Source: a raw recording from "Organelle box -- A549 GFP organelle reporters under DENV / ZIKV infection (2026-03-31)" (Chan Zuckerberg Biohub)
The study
Live A549 human lung adenocarcinoma cells, each well carrying one GFP-tagged organelle marker, were imaged in 3D on a spinning-disk confocal every 6 h, either uninfected (two replicate wells) or infected with dengue or Zika virus. The collection allows organelles and cell shape to be compared between conditions over time.

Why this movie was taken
It is one field of uninfected control well B4, a reference for the dengue-infected fields with the same marker; no virus was added here. Left panel: GFP-tagged PEX3, a peroxisome marker, as a maximum projection that may not span the whole cell depth. Right panel: label-free phase, one plane, reconstructed from brightfield. There are only 4 frames, at 0, 6, 12 and 18 h after the first frame, so cells can move, divide or detach unseen in between. Scale 0.352 µm per pixel; no clock time is stated. GFP is shown with gamma 0.7 and fixed contrast; the brightest parts can saturate. Bleaching, drift and focus are not corrected. No channel marks the nucleus or infection. The field was not chosen for any event.

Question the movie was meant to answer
In uninfected cells, what do the number, brightness and distribution of PEX3-GFP spots, and the cells' shape and density, look like over 18 h, and do they change?

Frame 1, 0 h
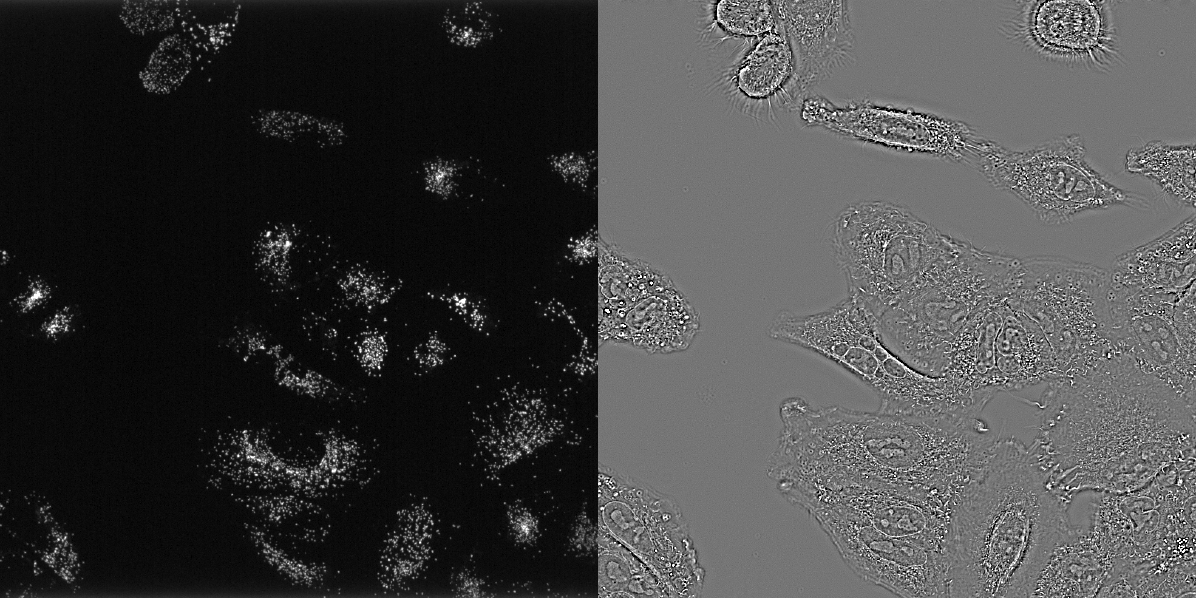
These A549 cells are maintaining a population of peroxisomes, small organelles that break down very-long-chain fatty acids, handle hydrogen peroxide and help make ether lipids. PEX3 sits in their membrane and docks PEX19, which delivers newly made membrane proteins. In other work, peroxisome number reflects growth and fission balanced against pexophagy, and microtubule motors set position. Flavivirus capsid binds PEX19 and peroxisomes are lost, although Zika capsid depletes them in A549 cells even when that binding is disabled (PMC8874546). This uninfected field shows how much the population varies without virus.

At the start, PEX3-GFP marks mostly discrete puncta, with little sign of tubules or diffuse signal, so the tag appears largely peroxisomal. Many cells gather their peroxisomes beside the nucleus, probably near the microtubule-organizing centre; in one large cell they form a crescent around a puncta-free area that matches the nucleus in phase. Others spread them widely. Brightness differs between cells, perhaps through expression level or cell thickness.

The cells form a subconfluent, spread epithelial-like island with open substrate around it. Three rounded cells at the upper edge keep retraction fibres, two of them side by side; they could be in or just leaving mitosis, or loosely attached. One cell in the island holds large vacuoles, so even uninfected cells are not uniform.

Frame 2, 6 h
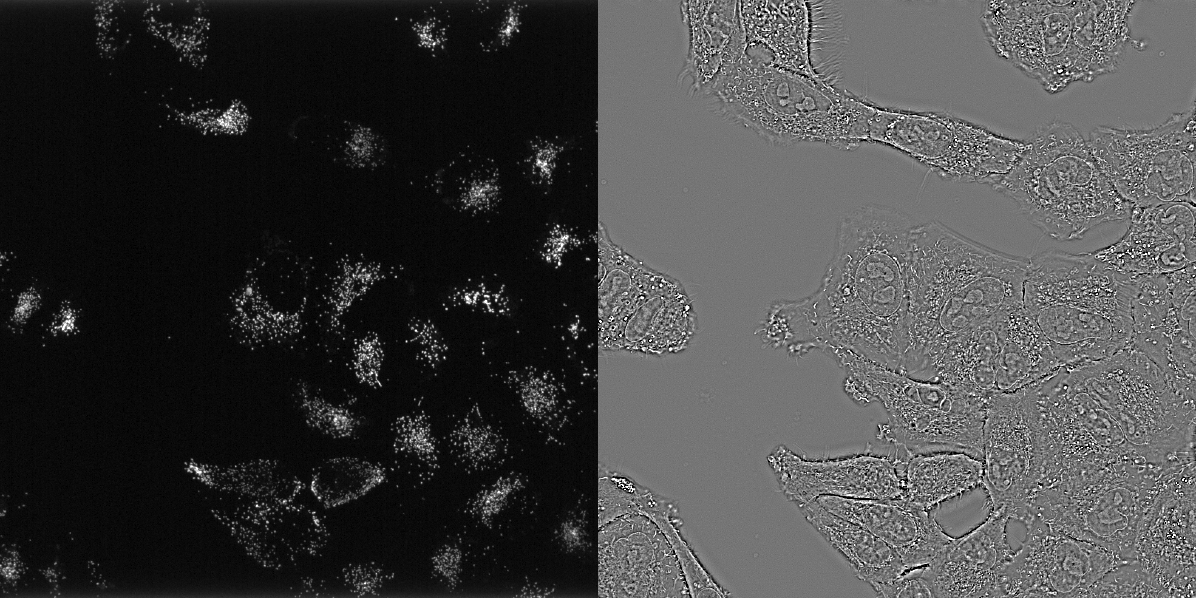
The uninfected cells are spreading, probably dividing, and filling their island while keeping their peroxisomes: cell-covered area rises from about 57% to 64% of the field, with about 2,200 detectable puncta both times. The isolated round cell at the upper edge has been replaced by a flat group, and two PEX3-GFP clusters of similar strength lie outside two adjacent nuclei. Division sharing peroxisomes between daughters fits, but another nucleus at the field edge shows that a further cell may have joined. Of the round pair, one cell may have flattened; a tall cell with retraction fibres along one side still stands there.

Where the large crescent cell lay, two compact cells sit end to end, with no clear nuclear outline. They may be its daughters, since the two neighbours below keep their nuclei, but cells could have moved in. Their puncta look finer and dimmer, forming a rim in one cell and gathering at the tip of the other; their height may put some outside the projection. A hole has opened beside one of them. The vacuolated cell persists, its vacuoles pressed against a rounded nucleus.

Most peroxisomes remain puncta, with a few rods or chains, but elongated spots are scarcely more frequent than at 0 h. In other work, peroxisomes elongate before DRP1-mediated fission; aligned puncta or movement could look similar.

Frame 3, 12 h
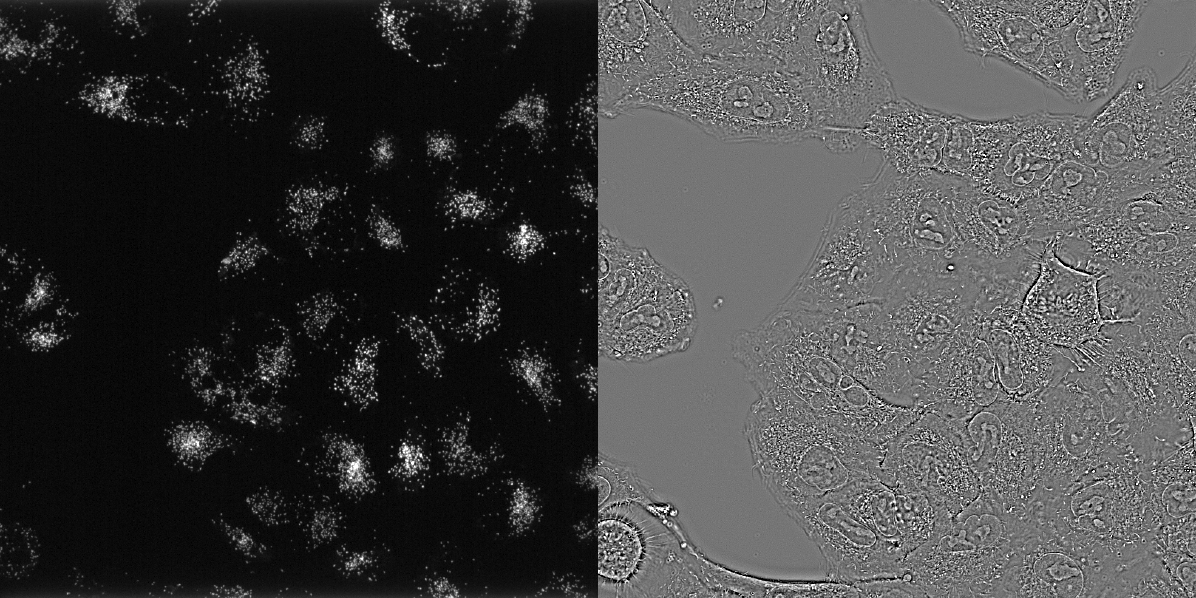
The uninfected cells have joined much of their territory into one sheet, covering about 77% of the field: the upper strand and the main island now meet, and the small hole between the lower cells has closed, though the group at the left edge is still separate. Spreading and migration probably did most of this, with division adding cells; more PEX3-GFP clusters now fill the island's interior, but lineages cannot be traced firmly across 6 h.

Peroxisomes remain abundant and mostly punctate, with typical spot brightness unchanged, so crowding brings no obvious loss or clumping. Where the two compact, dim cells lay, flat cells now hold bright clusters, which suggests that pattern was temporary and linked to cell height or recent division, although those cells may have moved. The vacuolated cell spreads its puncta in strands around its nucleus and vacuoles.

Inside the sheet, an angular cell has pulled in its margins, leaving fibres. Its nuclear outline is not visible, and wavy, rod-like structures crowd its centre, so it is probably entering mitosis with condensed chromosomes; its peroxisomes lie mostly to one side of this region. At the lower left edge, another cell has rounded up with fibres all around it, its dim puncta forming a ring around a clear centre. Mitosis is likely, but detachment is possible; HeLa and HEK293 cells gather peroxisomes at both spindle poles (PMC2633614), which this ring does not clearly show.

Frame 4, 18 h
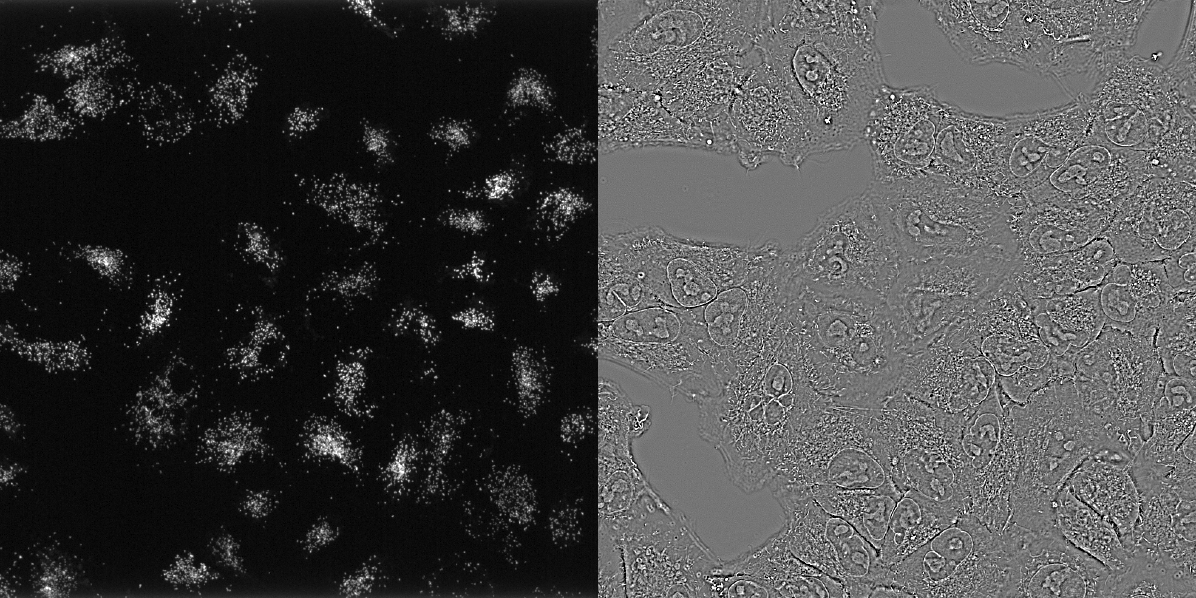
The uninfected cells keep filling their open space, now covering about 87% of the field. The separate group at the left edge has spread into contact with the main sheet, splitting the remaining gap in two. That group now has more nuclei and PEX3-GFP clusters, through division, entry from outside the field, or both.

Division probably continues. Where the angular cell stood, two small neighbouring cells carry compact clusters of equally bright, coarse puncta, which fits daughters sharing its peroxisomes, though neighbours could have moved in. In the lower part of the sheet, two compact cells face each other across a narrow cleft where a single flat cell with a clear nucleus lay at 12 h; they have no clear nuclear outline, and their puncta are dispersed and dim, as in the end-to-end pair at 6 h. The round cell at the lower left is gone and flattened cells occupy its place, through completed mitosis or detachment.

Peroxisomes remain abundant and mostly punctate, either gathered beside nuclei or dispersed. Beside the lower gap, the vacuolated cell has puncta in strands around its nucleus and several vacuoles, which exclude peroxisomes. Puncta have risen with the area occupied, to about 3,360 from 2,190 at 0 h, leaving their density per cell-covered area almost unchanged. Over 18 h, then, growth and crowding rearrange peroxisomes without evident general depletion; this is the baseline for judging infected cells.

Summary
PEX3-GFP marks peroxisomes, whose number in a cell reflects growth, fission, inheritance at division and pexophagy, and whose position depends largely on motors and cell shape. These steps are known from other work; the movie shows only their combined outcome.

At 0 h, a loose island of uninfected A549 cells held discrete peroxisomes, gathered beside nuclei in many cells and dispersed in others. By 6 h, the isolated round cell had been replaced by a flat group with two peroxisome clusters, which fits inheritance by two daughters, and two compact cells lay in place of a large one. By 12 h, the upper strand had joined the island, an angular cell had lost its visible nuclear outline and was probably entering mitosis, and a lower-left cell had rounded. By 18 h, small cells with bright clusters stood in place of the angular cell, another compact pair had appeared, the round cell was gone, and the left group had joined the sheet. One vacuolated cell remained recognizable throughout. Spreading, migration and probably division crowded the cells while they kept abundant, mostly punctate peroxisomes.

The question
The movie answers this partly. Cell-covered area rises from about 57% of the field at 0 h to 64%, 77% and 87%. Detectable puncta rise from about 2,190 to 2,200, 2,870 and 3,360, so their density stays at 78–87 per 1,000 µm² of cell-covered area, and typical spot brightness does not change. There is no evident general depletion, lasting clumping or dimming; the added puncta come with the added cell area. A few rods or chains appear, without a clear trend. Brightness and distribution differ between cells in every frame; tall, compact cells often look dimmer. Puncta merge in crowded clusters and the projection may miss part of the depth, so these counts are relative, and per-cell numbers were not measured. Another field of the same well has 61–78 puncta per 1,000 µm², so one field cannot represent the well.

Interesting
1. Peroxisomes may be inherited in roughly matched shares. The two clusters replacing the isolated round cell at 6 h have total signals within about 12% of each other, and two small cells where the angular cell stood carry puncta as bright as its own. Confidence is moderate for division, low for equal sharing, since lineage is inferred; peroxisome partitioning at spindle poles is reported in HeLa and HEK293 cells (PMC2633614). Test with a DNA marker, imaging every few minutes and full-depth counts in both daughters.

2. The end-to-end cells at 6 h, the round cell at 12 h and the compact pair at 18 h have finer, dimmer puncta. All are tall or pulled in, and flat cells where the 6 h pair lay have bright clusters by 12 h, so peroxisomes outside the projected depth probably explain much of this; a temporary state after division is the alternative. I am confident of the pattern, not its cause. Test with full stacks, endogenous PMP70 or catalase staining, and lineage tracking.

3. The left-edge pair keeps two compact clusters from 0 to 12 h. At 18 h, after the group joins the sheet, one cell's peroxisomes form a long band and two others stay compact, all on the outer side of nuclei that lie close together. Contact or spreading might reposition peroxisomes, but newly arrived or divided cells could explain it; confidence is low. Test by tracking cells on micropatterns with a centrosome marker, then disrupting microtubules.

